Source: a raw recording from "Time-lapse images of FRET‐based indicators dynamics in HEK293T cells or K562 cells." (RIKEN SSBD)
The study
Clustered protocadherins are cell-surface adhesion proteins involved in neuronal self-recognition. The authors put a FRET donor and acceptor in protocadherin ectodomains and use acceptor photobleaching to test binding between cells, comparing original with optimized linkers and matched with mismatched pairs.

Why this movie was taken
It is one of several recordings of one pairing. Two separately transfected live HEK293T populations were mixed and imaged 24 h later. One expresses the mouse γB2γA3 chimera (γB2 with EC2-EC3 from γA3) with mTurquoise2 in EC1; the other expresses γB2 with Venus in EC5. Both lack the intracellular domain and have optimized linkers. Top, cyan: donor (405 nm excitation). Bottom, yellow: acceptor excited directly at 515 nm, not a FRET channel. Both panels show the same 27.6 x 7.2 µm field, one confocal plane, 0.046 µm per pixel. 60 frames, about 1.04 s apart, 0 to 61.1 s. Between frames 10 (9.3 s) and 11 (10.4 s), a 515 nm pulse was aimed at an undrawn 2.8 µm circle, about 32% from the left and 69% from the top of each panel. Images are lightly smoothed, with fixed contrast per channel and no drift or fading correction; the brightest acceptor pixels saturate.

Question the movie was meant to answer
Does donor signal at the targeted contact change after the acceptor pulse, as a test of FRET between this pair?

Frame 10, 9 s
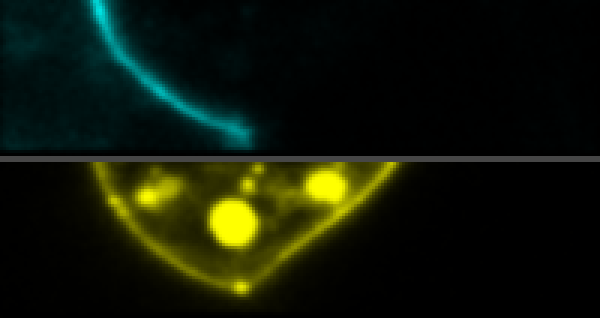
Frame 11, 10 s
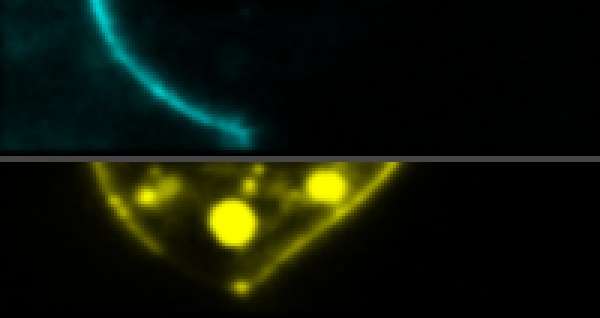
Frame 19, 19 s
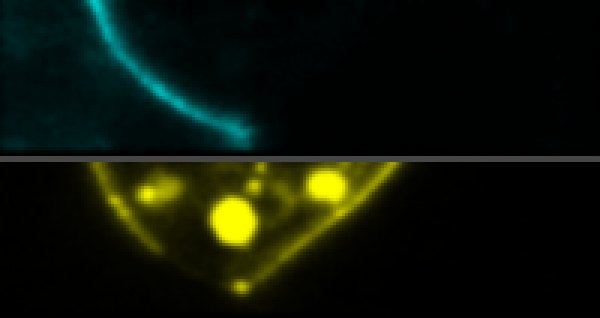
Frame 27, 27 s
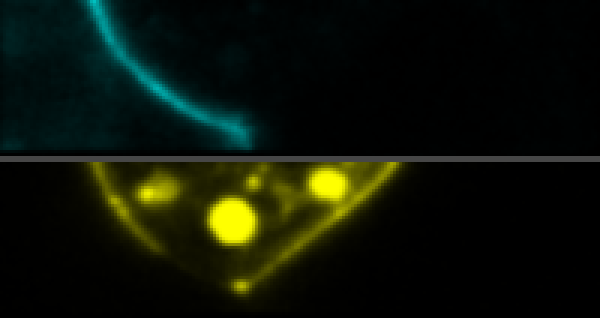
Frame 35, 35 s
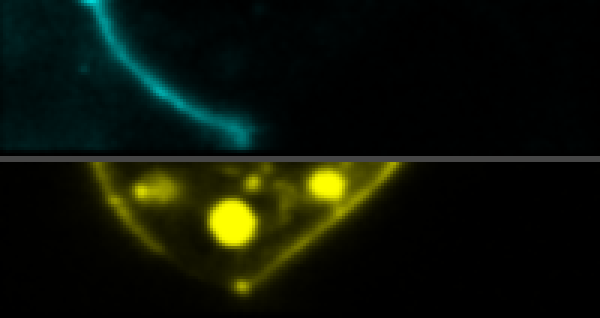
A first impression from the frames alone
The beam also dims some free membrane, giving an unplanned control for γB2 mobility without a visible partner. Seen: after the pulse the free edge next to the tip is dimmer than the rest of that edge, and the close-ups still show a dim-to-bright gradient there at 61 s. No donor membrane is detected along most of this edge. Inference: if the gradient persists, γB2 is slow even away from a labelled partner, which would argue against trans contact as the brake and favour cis-assembly or crowding. The earlier notes said no free membrane was bleached for comparison; this partly bleached stretch may supply one. Caveats: the stretch is short, lies beside a saturating cluster, and may face an unlabelled cell.

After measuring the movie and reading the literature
Free-edge dimness mostly predates the laser pulse
The dim stretch of cell edge beside the bleached contact was already dim before the laser pulse; the pulse removed only about 6% more signal there, which cannot be assigned to the membrane, so it is not a usable mobility control.

The decisive test, a deliberate bleach on a truly free edge, was not done and cannot be run on these data. What follows is one edge in one cell.

The reader saw the Venus cell's free edge dim next to the tip and brighter further up at 61 s, and suggested that the beam had bleached partner-free membrane, giving a mobility control.

The gradient is real and donor is nearly absent there. But in frames 1-10 the edge already climbs from 94 grey levels at 1 µm to 168 at 5-6 µm, and its log slope is 0.129/µm before, 0.132 just after and 0.121 at the end. This meets one of the reader's own refutation criteria: most of what the eye sees predates the pulse.

A small further loss is timed to the pulse. At 0.8-1.4 µm the raw signal falls to 0.940 of the rest of the edge, below all 50 placebo times. Raw losses match those at equal distance on the contact side, so a beam skirt is the likely cause. It is not unique in space: a stretch 6 µm from the beam centre drops more at the same frame, for an untested reason.

Whether the near-tip loss lies in the membrane is not shown. About two thirds of the signal there is interior haze, which falls to 0.77. Removing half of the haze brings the step to 0.989, within placebo; removing all gives 1.095, probably an overcorrection. A two-component fit puts the loss in the pedestal. The same estimator does detect bleached contact membrane (0.105 and 0.79), but injection shows that a ridge loss below 10-15% could be missed.

The time course points both ways. Against my reading, the raw near-tip deficit barely shrinks, 0.931 to 0.951, and raw skirt deficits persist or deepen in 2 of 2 other movies with donor-poorer edges. For it, the normalised slope over 0.8-3 µm falls from 0.053-0.072 to 0.013/µm while the contact gap persists, the second refutation criterion at face value. The edge shifts outward, and some flattening is loss appearing further along. Slow and mobile free γB2 both remain possible.

The source paper measures only the bleached circle and reports no FRET for different pairs. This contact is therefore not expected to be γB2 trans-bound, and comparing it with a free edge would not isolate trans-binding. The contact-versus-free comparison exists for LI-cadherin; I found none for γ-protocadherins.

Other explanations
(1) Slight real bleaching of the free ridge by the skirt. For: pulse-timed raw step, radial match with the contact edge. Against: no ridge loss with half or full haze removal; larger drop at 4.4 µm outside the beam. Not excluded.
(2) Slow γB2 on free membrane. For: raw near-tip deficit 0.931 to 0.951; raw deficits persist in 2 of 2 other movies; a 1D model with D of 0.05 µm²/s predicts 0.725 at 0.8-1.2 µm against 0.896 observed. Against: normalised gradient flattens; end-of-movie scatter along the edge is 8%; the model ignores membrane out of plane, delivery and any barrier at the cluster.
(3) Mobile γB2 on free membrane. For: flattening while the contact gap persists. Against: part of the flattening is loss appearing at 2-3 µm (0.963 to 0.911), and the edge moves. Not separable from (2).
(4) Tip-cluster spill-over. Plausible at 0.4-0.8 µm; untested as the cause of the loss at 0.8-1.4 µm. In the 8-bit movie the cluster peaks at 230-242 before the pulse.

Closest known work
Nearest opened: PMC3478510. LI-cadherin-YFP FRAP, D = 0.12 µm²/s trapped in contacts and 0.42 diffusing freely as a cis-dimer; same question (contact versus free mobility), different cadherin, deliberate bleaching. PMC8593154 (opened): source paper; same assay, no mobility measurement. PMC11830823 (opened, passages): γB4 lacking its intracellular domain forms ordered zigzag arrays at contacts by electron tomography; no mobility in the passages read. PMC4728362 (abstract only): mobile and immobile E-cadherin in junctions. No γ-protocadherin free-edge FRAP was found in the searches, which are not exhaustive. Nothing established here is new.

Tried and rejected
Could not be run: a deliberate bleach on a free edge, a partner-free check in transmitted light, raw unsmoothed data. Tried: post/pre maps; unwrapped ridge profile; several reference stretches, which give near-tip end values of 0.90-0.96; pedestal subtraction and step fits; 1D diffusion, D 0-0.3 µm²/s, rejected as a quantitative free-edge test, its contact fits only suggesting slow exchange (D about 0.01 µm²/s or below); two-component fits, unstable in late frames, and injected losses; placebo pulse times, which corrected my first view that the raw step was no more than scatter; edges in other movies. Processing: Gaussian smoothing and 8-bit display mix ridge, haze and tip cluster, so they could create or hide a ridge loss of a few percent; they cannot create the pre-pulse gradient or a pulse-timed step. No averaging in time or projection is in the movie; single-plane imaging leaves out-of-focus bleaching unseen.

